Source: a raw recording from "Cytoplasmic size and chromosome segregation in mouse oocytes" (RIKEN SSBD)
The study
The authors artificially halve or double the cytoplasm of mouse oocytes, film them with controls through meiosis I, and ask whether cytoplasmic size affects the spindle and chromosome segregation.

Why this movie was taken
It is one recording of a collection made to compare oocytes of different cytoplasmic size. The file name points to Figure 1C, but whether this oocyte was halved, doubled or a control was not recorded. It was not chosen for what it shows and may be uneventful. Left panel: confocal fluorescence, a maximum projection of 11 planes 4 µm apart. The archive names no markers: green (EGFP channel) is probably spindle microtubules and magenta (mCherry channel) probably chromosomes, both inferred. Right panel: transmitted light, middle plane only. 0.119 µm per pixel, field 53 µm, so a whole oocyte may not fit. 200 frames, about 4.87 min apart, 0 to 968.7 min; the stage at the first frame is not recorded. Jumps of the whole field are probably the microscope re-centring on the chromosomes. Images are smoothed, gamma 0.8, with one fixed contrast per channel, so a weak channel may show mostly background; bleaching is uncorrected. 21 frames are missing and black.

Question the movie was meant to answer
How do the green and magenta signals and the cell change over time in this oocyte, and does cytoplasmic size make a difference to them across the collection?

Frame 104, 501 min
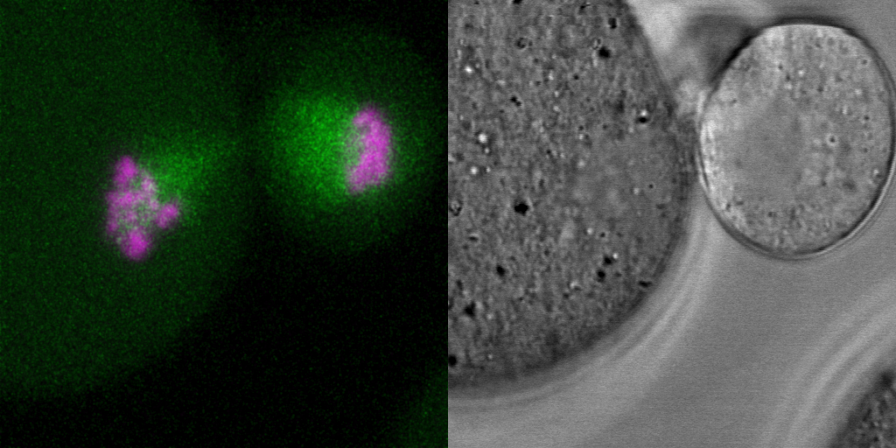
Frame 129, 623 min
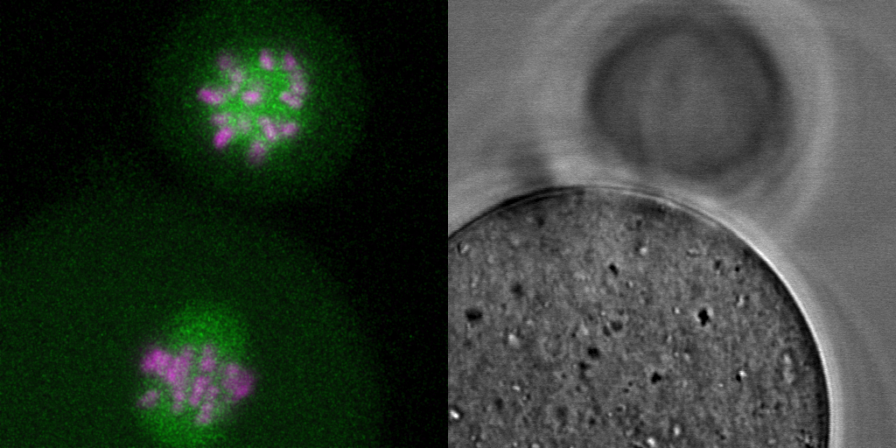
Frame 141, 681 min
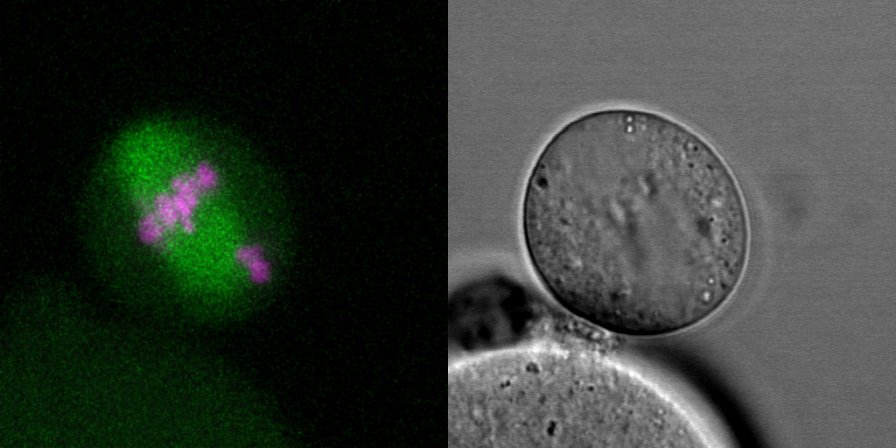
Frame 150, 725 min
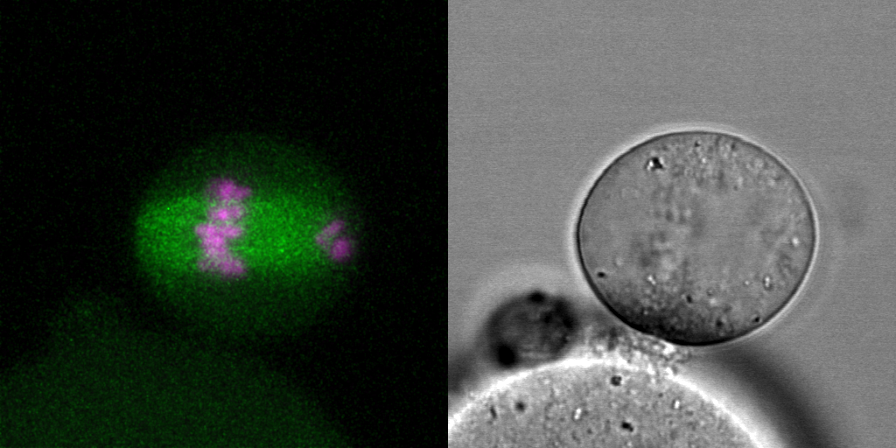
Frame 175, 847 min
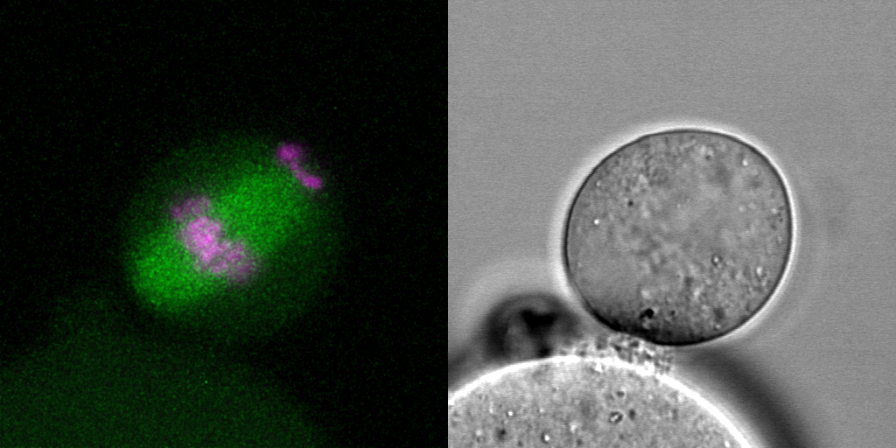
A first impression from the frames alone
The polar body builds a spindle as long as the oocyte's in roughly a tenth of the volume. Seen: the polar-body spindle measures about 23-25 µm from 681 to 954 min in a 26-28 µm cell. The late meiosis I spindle was about 23 µm in a cell estimated at 55-58 µm, and the new oocyte spindle was about 21 µm at 511 min. Known: many spindles shorten when cytoplasm becomes limiting. Inference: this division is a natural size experiment with shared markers and origin, and here spindle length did not fall with volume. The polar body may have inherited more than its share of spindle components, since it kept the broader microtubule fan at 438-467 min. Length may also be set by chromatin or motors rather than by component supply. Tilt, different meiotic stages and the estimated oocyte diameter weaken the comparison.

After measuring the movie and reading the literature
Polar-body spindle as long as egg's, sometimes
In this recording the small cell that a mouse egg discards, about a tenth of the egg's volume, builds a division spindle about as long as the egg's in flattened images, and across four recordings this is clear in two, on and off in a third and absent in the fourth.

The decisive test, 3D spindle length, cannot be run: only maximum projections exist, and a tilted spindle looks short in them. Within that limit, polar-body and oocyte spindle lengths agree clearly in 2 of 4 pairs.

After meiosis I a mouse oocyte leaves a small polar body with as many chromosomes as itself but little cytoplasm. If supply from the cytoplasm set spindle length, the polar body's spindle should be shorter. In L33 the polar body is 25.7 µm across (26 clean frames) and the oocyte 55-56 µm, a volume ratio near 0.10. The polar-body spindle measures 22.2 µm (54 frames), the late meiosis I spindle 21.5 µm, and the oocyte's meiosis II spindle 18.0 µm, or 21.6 µm at best. The oocyte's value swings in a way that suggests tilt, so I read "equal", not "longer". In the same frames the polar body reaches at least 0.9 of the oocyte in 9 of 14. The meiosis I comparison is weaker, as that spindle is wider and at another stage.

The other movies cut the claim down. L28 agrees: ratio 0.94, 8 of 12 frames, with a narrower polar-body spindle. L6 is mostly against: ratio 0.78, 23 of 61 frames, although it matches for a stretch (22.0 against 20.3 µm). L2 is against: ratio 0.80, 4 of 15 frames, in a badly formed array. Polar-body arrays also stretch, bend or collapse, so cell shape and health matter. Polar-body volume was measured only in L33.

The cause is untested. The reader suggested that the polar body inherits extra spindle components. At its peak in late telophase the polar-body half-spindle is the brighter one in all four movies, partly clipped by saturation in L33. Yet L2 starts bright and ends short, and L28 reaches full length with less signal than its oocyte, so inheritance does not predict length. The chromosome signal, a rough depth control, is 1.13 in L33, so depth explains only part of its 1.54-fold green excess. In L33 free label in the polar body is only a fifth lower than in the oocyte, which fits control by concentration and force balance, but the label may be EGFP-Map4, used elsewhere by this laboratory, not tubulin.

The nearest paper opened, PMC4728387, already argues that cytoplasmic content and not volume sets mammalian meiotic spindle size. What remains is the comparison within one division, and that it holds only in some pairs. The source paper's full text was not available. I score this as a modest new case of a known kind.

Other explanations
1. PB inherits more than its share of spindle components. For: late-telophase half-spindle signal is larger on the PB side at its peak in all 4 movies (up to 2.8 in L33, 2.2 in L28, 2.0 in L2, 1.5 in L6), though earlier frames are nearer 1 or below. Against: it does not predict length, since L2 has a high telophase ratio and a short PB spindle, and only L33 keeps more signal in MII. About 20% as the main cause; it may contribute in L33.
2. Length does fall with volume or cell shape, and L33/L28 look equal by chance of tilt or time. For: L6 and L2; the oocyte's tilt in L33. Against: L28's oocyte spindle lies in profile with a clear plate and the L33 MI and oocyte in-profile values are not above the PB's at the same threshold, apart from early MI at 24-25 µm. About 20%.
3. The PB spindle is capped or stretched by the cell wall (22 µm in a cell of about 24-28 µm). For: it reaches near both cortices; L6 and L28 arrays change shape with flattened or collapsing PBs. Against: L28 and L33 match oocytes that have no such cap. About 15%.

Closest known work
Nearest: PMC4728387 (opened). Mouse/pig germinal vesicle exchange; concludes that ooplasmic components and not cytoplasmic volume set meiotic spindle size in mammalian oocytes. Same: length not following volume. Differs: between species, whole oocytes, no polar body. Left as new: a same-division comparison of polar body and oocyte, and that equality holds in only some pairs.
PMC4757572 (opened): fused 2-cell blastomeres; doubling cytoplasm with nuclei gave no significant change (32.4 vs 35.3 µm), tripling did (40.7), doubling without the second nucleus did (42.9). Differs: mitosis, enlarged cells. Its rule (more cytoplasm per nucleus, longer spindle) would predict shorter PB spindles: seen in L6 and L2, not in L33 or L28.
PMC7253481 (opened): same laboratory, live MI and MII spindles, EGFP-Map4; MII spindles form fast. No passage on PB spindle size found.
PMC12800424 (opened) and PMC7341875 (opened): embryo size and spindle defects; MI spindle length and PB size. No PB spindle length found.
Good 2013 and Hazel 2013 (Xenopus scaling), cited in PMC4728387, were not opened.

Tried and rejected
- My first wording counted L6 as a repeat from frames 177-189. The whole-window test gives 23 of 61 frames, so that count is withdrawn.
- My first wording said the high telophase signal was special to L33. L28 (up to 2.2) and L2 (up to 2.0) reach similar ratios, so that is withdrawn; the L28 figures were not background-subtracted.
- Thresholds 0.3, 0.5 and 0.7 in L33: order of medians unchanged.
- Overall PB diameter of 32.7 µm in a check: from merged segmentations; replaced by 26 clean frames.
- Oocyte circle fits in L28, L2 and late L6: unreliable, so no volume ratios claimed. Early L6 gave 71-74 µm, so L33 at 57 µm is probably a halved oocyte (inference).
- Half-spindle splits before furrowing, and L28 frame 114: wrong split position, discarded.
- Projected signal as microtubule mass: not valid, since a maximum projection does not sum depth.
- Ten searches returned no PB versus oocyte spindle length comparison; open titles and abstracts only.

